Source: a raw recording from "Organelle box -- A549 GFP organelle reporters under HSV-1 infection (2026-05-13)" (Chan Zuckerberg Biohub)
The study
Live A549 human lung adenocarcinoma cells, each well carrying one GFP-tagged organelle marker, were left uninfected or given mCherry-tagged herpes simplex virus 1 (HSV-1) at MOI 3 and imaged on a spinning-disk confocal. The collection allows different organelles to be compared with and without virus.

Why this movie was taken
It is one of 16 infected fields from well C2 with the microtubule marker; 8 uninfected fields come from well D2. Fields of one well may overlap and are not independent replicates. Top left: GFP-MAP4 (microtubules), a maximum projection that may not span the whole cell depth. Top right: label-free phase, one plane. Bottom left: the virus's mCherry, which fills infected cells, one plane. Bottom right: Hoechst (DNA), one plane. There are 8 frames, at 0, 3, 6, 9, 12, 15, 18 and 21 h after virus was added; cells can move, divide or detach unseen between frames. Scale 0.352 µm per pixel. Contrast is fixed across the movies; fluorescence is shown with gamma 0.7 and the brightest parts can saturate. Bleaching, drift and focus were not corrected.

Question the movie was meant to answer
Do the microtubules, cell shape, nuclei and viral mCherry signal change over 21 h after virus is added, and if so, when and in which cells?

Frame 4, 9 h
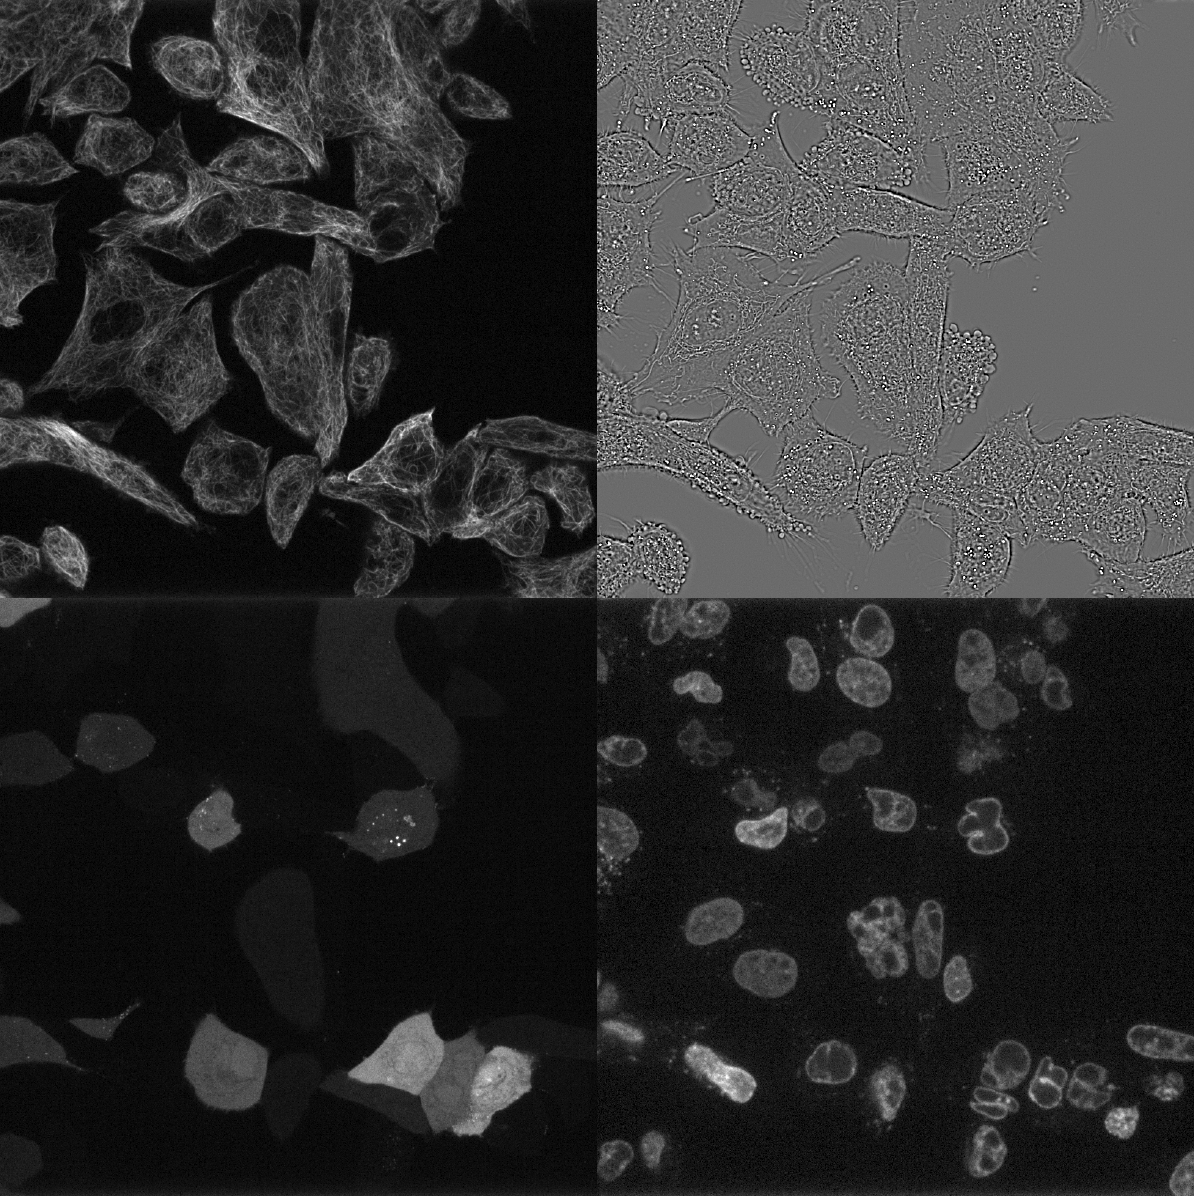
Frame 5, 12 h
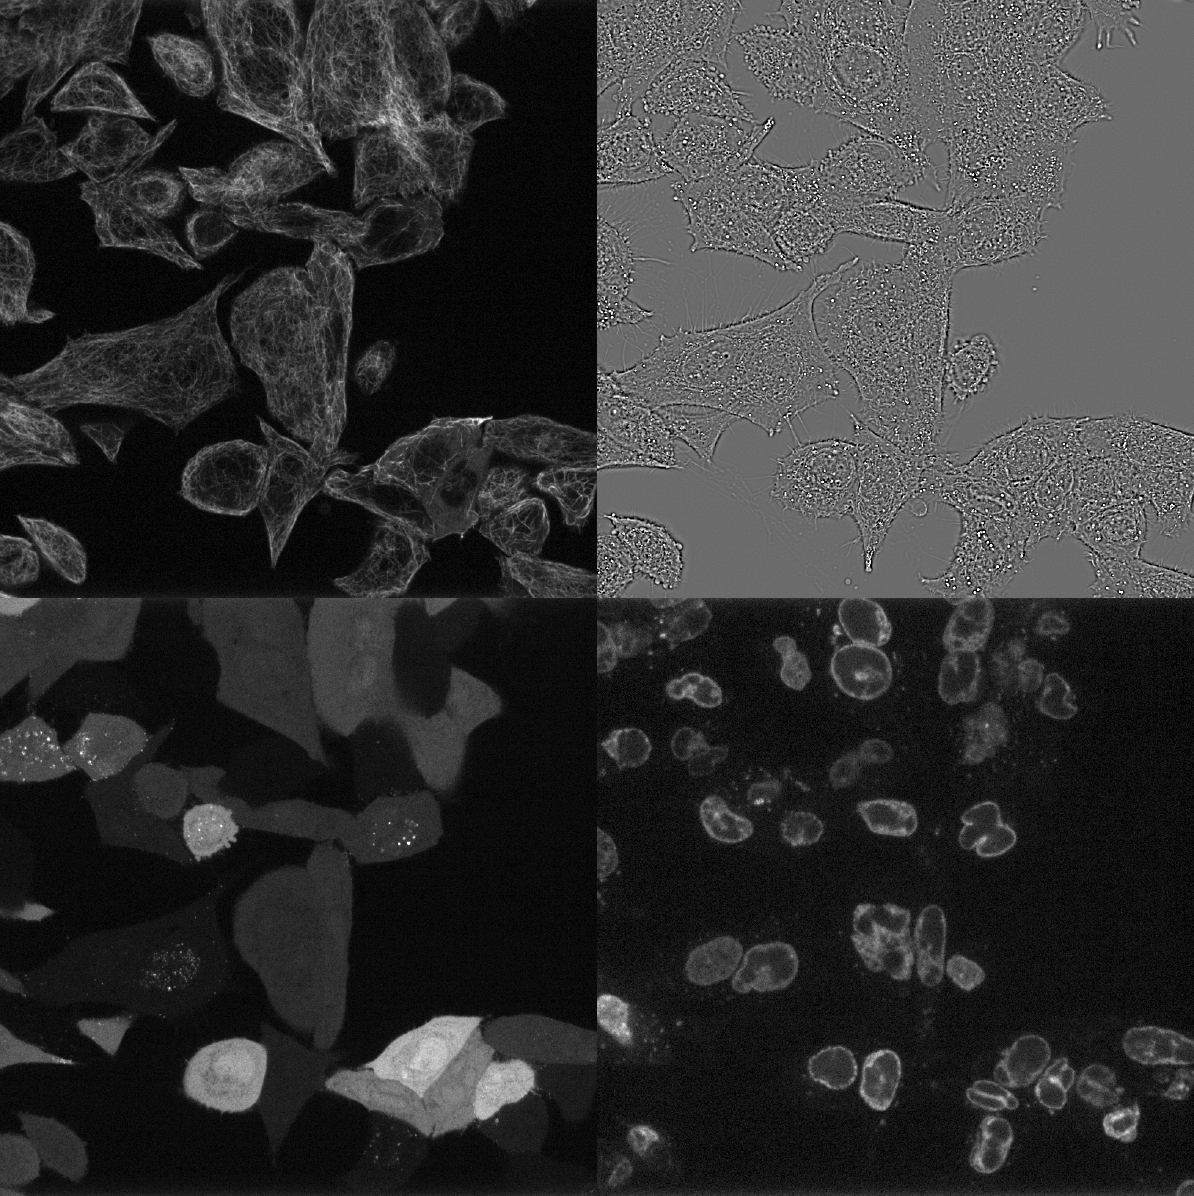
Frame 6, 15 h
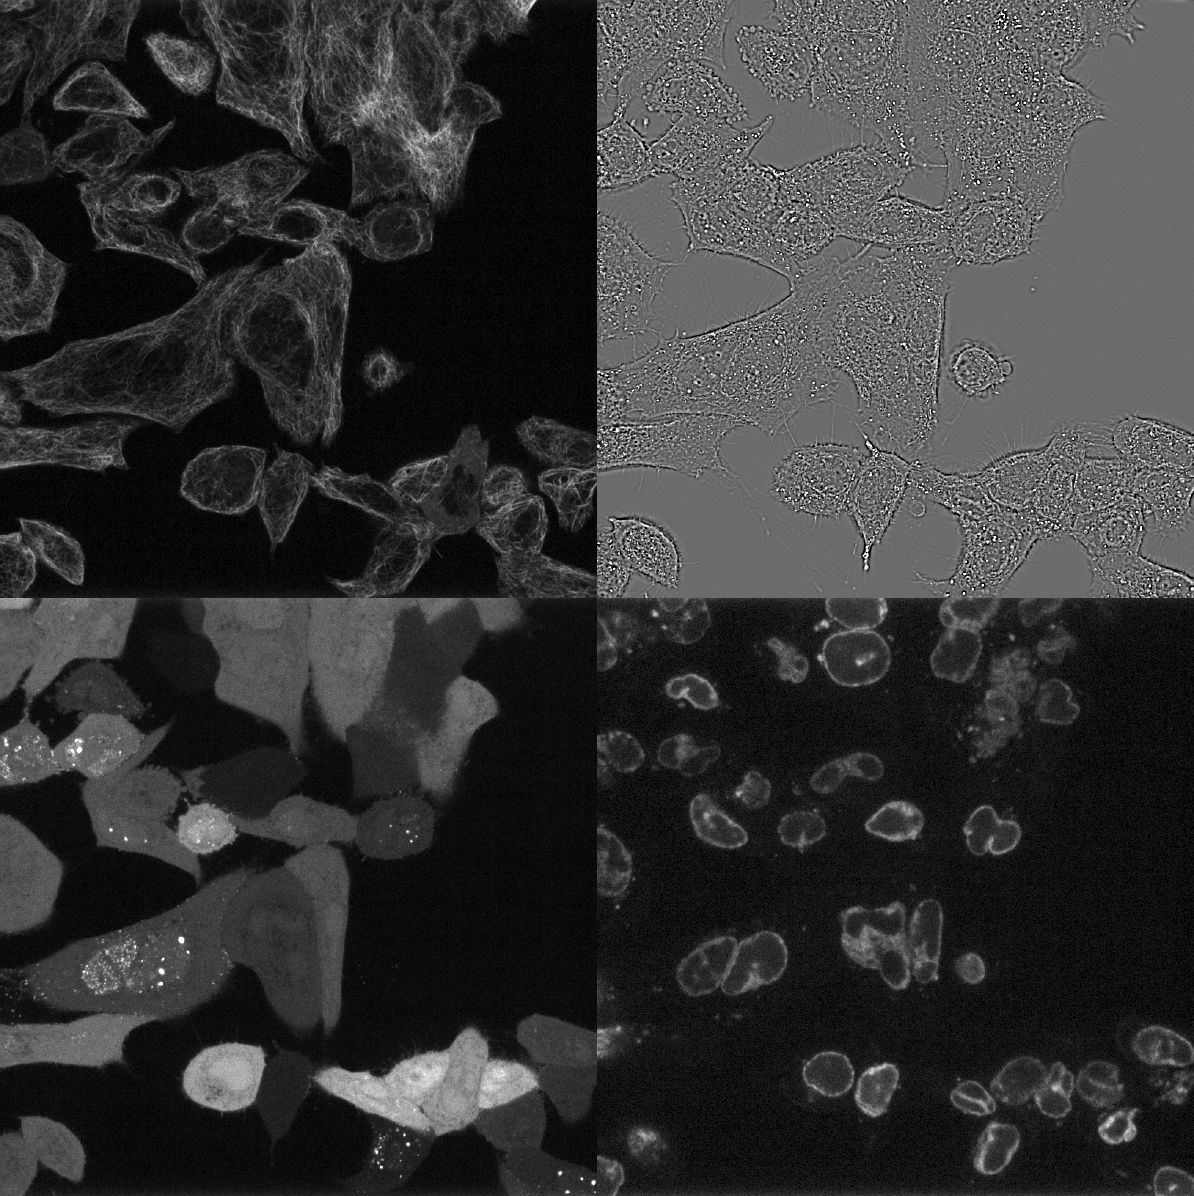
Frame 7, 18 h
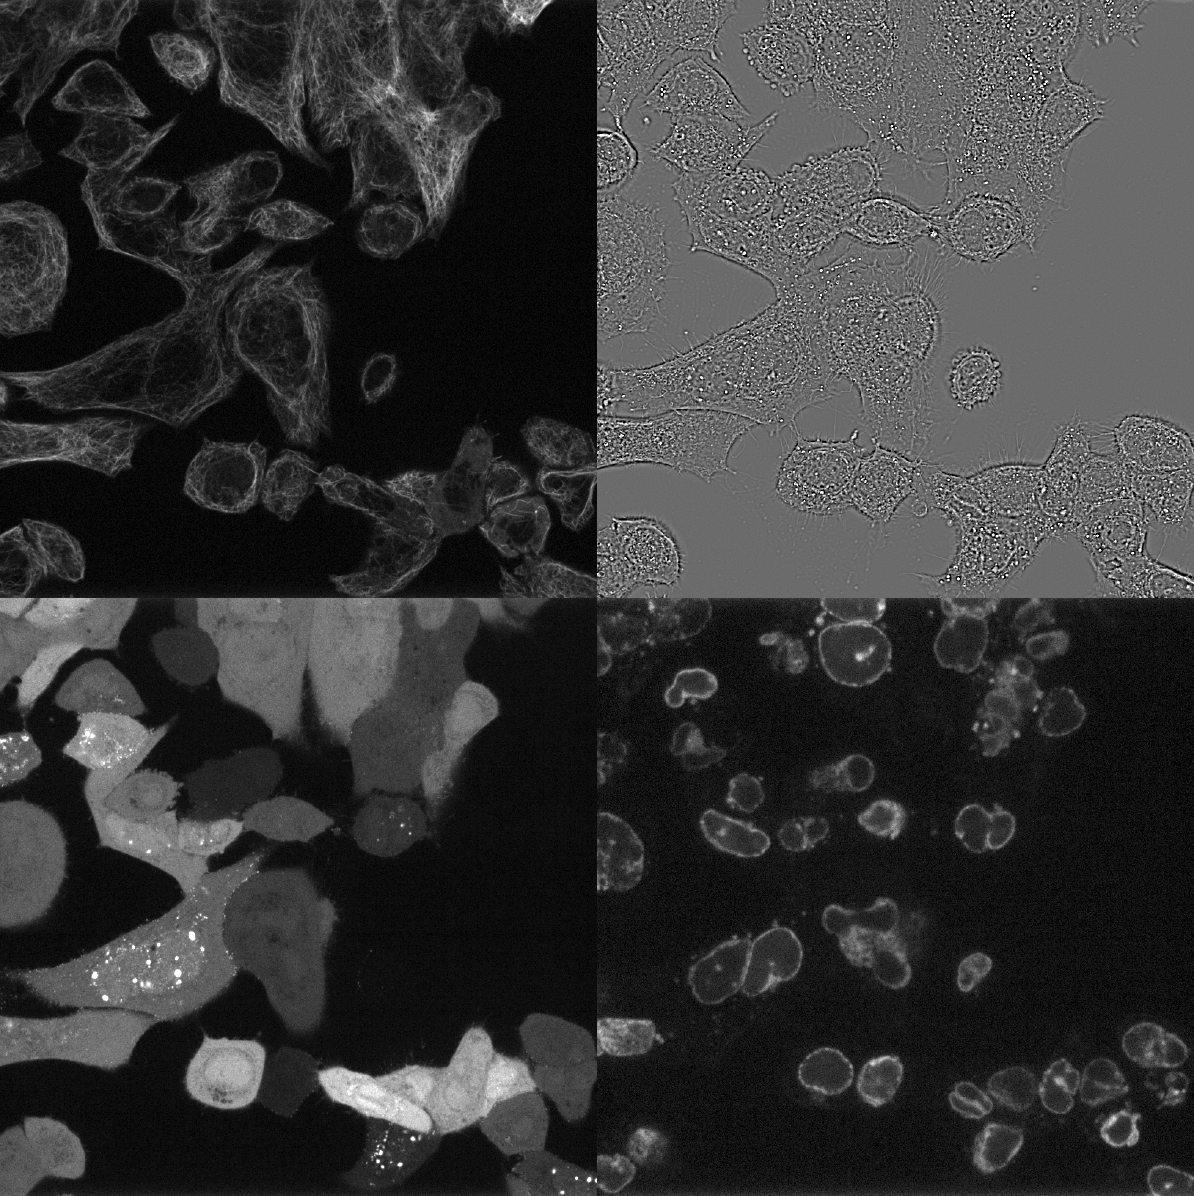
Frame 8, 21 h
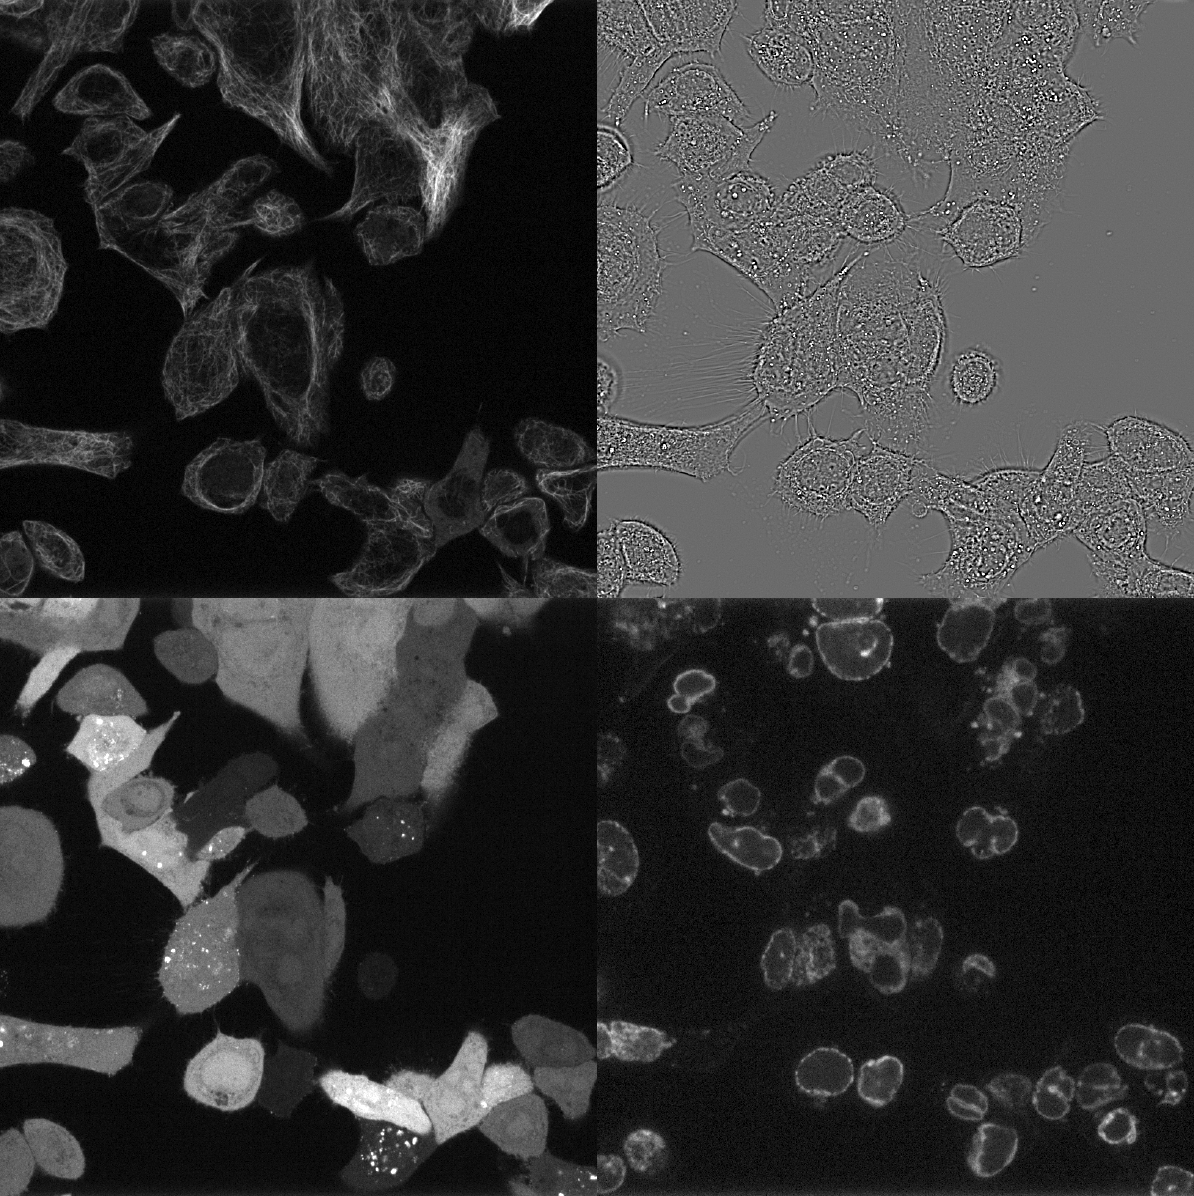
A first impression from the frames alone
Two nuclei that appear to share one cytoplasm acquire viral mCherry puncta one after the other, then the puncta coarsen and scatter. Seen: at 12 h fine mCherry puncta lie over the right nucleus only, while faint diffuse mCherry looks equal across the cell. At 15 h the left nucleus is packed with fine puncta and the right carries fewer, larger ones. At 18 h the fine array has thinned and large puncta stand out over and around both nuclei. At 21 h the puncta are smaller and more dispersed in the rounded cell. Both nuclei hollow in Hoechst over the same period. Inference: each nucleus may run its own viral timetable, from fine foci to coalescence to release, even with shared viral proteins. Alternatively, two cells at different stages may have just fused. One optical plane cannot prove a nuclear location, and with four time points the fine and coarse puncta may be unrelated populations.

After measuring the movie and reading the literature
Nuclei of fused infected cells briefly out of step
Two neighbouring herpes-infected cells at slightly different stages of infection appear to merge, and their two nuclei, now side by side in what looks like one cytoplasm, show bright viral spots and emptying of their DNA one frame (about three hours) apart.

Fusion here is inferred: no membrane marker, dye-mixing test, z-stack or frame between 9 and 12 h exists.

The first reader saw two touching nuclei in one spread cell gain viral mCherry spots in turn. The pixels bear this out for this one cell. At 12 h the right nucleus holds 34 spots and the left six faint ones; at 15 h the left holds 39 fine spots and the right 18 fewer, brighter ones; at 18 h both carry a few large spots mostly along the rim. DNA staining gives the same order: the right nucleus is hollow at 12 h (core/rim 0.72), the left still filled (1.03) and hollow by 15 h (0.72). An automatic segmentation agrees in order but with a smaller 12 h gap (0.72 v 0.88). The two nuclei share each frame and the channels are raw single planes, so bleaching, drift or projection cannot make the lag. The last step, dispersal at 21 h, is untestable because the cell has retracted.

The likely explanation lies in earlier frames. At 6 and 9 h the nuclei belong to two bodies, with a cleft and overlap border, and the lower cell looks more granular. At 12 h there is one outline. Diffuse mCherry is then similar on both sides while rising about ninefold, although neighbours differ several-fold. Fusion of two out-of-phase cells, the reader's alternative, fits best (80%); tight overlap remains (15%).

How general is it? Pairs were followed in two of three other infected fields. A survey of touching nuclei with equal mCherry found hollow-plus-filled pairs in 5 of 10 at 9 h, but 2 of 19 at 12 h and 1 of 20 at 15 h; pairs with unequal mCherry showed them too (3/7, 3/9, 2/8). So a lag is mostly transient and not distinctive of shared cytoplasm. If cells one step apart fuse, their nuclei will be one step apart; no separate nuclear clock is needed. Herpes viruses are known to fuse cells and infect neighbours unevenly. The nearest paper opened, PMC8673650, shows mCherry-VP26 spots with chromatin marginalisation; tagged VP26 can aggregate. The record does not name the tagged protein, and many hollow nuclei lack spots.

One of three followed pairs departs from this. In C2_3 a nucleus stays filled to 21 h beside a hollow one, its centre 1.75-2.47 times brighter in Hoechst, with mCherry equal within 10% at 6-15 h. It did gain weaker spots at 9-12 h, so it was not untouched. A lasting separate course is thus possible in one cell, at about 25%. Next: minute-scale z-stacks of fusing pairs with a membrane marker and viral DNA label.

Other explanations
1. One long-standing binucleate cell whose nuclei run independent timetables (the first reader's lead). Against: separate bodies with a cleft at 9 h. 5%.
2. Two unfused cells overlapping or pressed together. For: no membrane marker; no direct mixing test; equal mCherry can occur by chance. Against: mCherry stays similar through a ninefold rise while neighbours differ up to 14-fold, one smooth outline, both nuclei retract together by 21 h. 15%.
3. Puncta above or below the nuclei, or a focal-plane effect. Against: they fill the nuclear outline, the punctate nucleus is also the hollow one, and they later line the rim. Axial position untested. 15%, compatible with any of the above.
4. Fine and coarse puncta are unrelated. Undecidable at 3 h spacing; fewer and larger suits coalescence but equally dissolution plus new formation.
5. The second nucleus received virus through the fusion rather than being already infected. It was not visibly hollow or red beforehand; both remain possible (about 50:50).

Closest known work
Nearest: PMC8673650 (opened in part): live Vero cells, HSV-1 VP26-mCherry with Hoechst at 4, 8 and 12 h; capsid signal sits in chromatin-empty regions while chromatin moves to the rim. Same: nuclear mCherry spots with hollowing. Differs: no fused cells or paired nuclei in the passages read. What is left as new: only the pairing of two out-of-step nuclei in an apparently fused cell, followed in time.
PMC3432071 (opened in part): tagged VP26 forms nuclear aggregates depending on tag, cell type and progression. Same: large nuclear puncta. Differs: no paired nuclei in passages read.
PMC6546242 (opened in part): replication compartments grow and coalesce, and proteins can spread between compartments of one nucleus. Differs: one nucleus.
PMC5676043 (opened in part): live imaging of cell-to-cell variability in HSV-1 infection. Same: neighbours differ. Differs: separate cells.
PMC5962101 (opened in part): HSV-1 cell fusion and host control; nuclei counted in fixed Vero syncytia. Differs: no nuclear stage.
PMC8537622 (opened in part): review; HSV syncytia often have no more than 10 nuclei. PMC13556964 (opened in part): HSV-1 syncytium review; returned passages do not treat nuclear timing.

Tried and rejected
- DoG contrast per cytoplasm is unusable: cytoplasm is at background before 12 h and the second nucleus's column reads 'inf' in C2_3 and C2_13.
- Puncta thresholds scale with cytoplasm, so late counts are not comparable; only 12 h and 15 h contrasts are relied on.
- Core/rim at 18 h (0.84, 0.91, main cell) is affected by ellipses that miss the rim; in the pictures both nuclei are hollow.
- C2_13 pair: 0.87 v 1.31 at 6 h, then 0.83 v 0.80 at 9 h; later values (0.90 v 1.10; 1.09 v 0.97) do not track cleanly and the ellipses fit poorly.
- Survey: automatic segmentation sometimes merges touching nuclei or drops known pairs (C2_3 is missing at 15 h, the main pair is not counted as mixed at 12 h); equal mCherry does not prove one cytoplasm; the same pairs recur across times, so counts are not independent and no test of significance was made.
- A three-nucleus C2_3 cell was too crowded to score.
- Searches found no paper on stage differences between nuclei of HSV-fused cells; they cover titles and abstracts of open papers only.

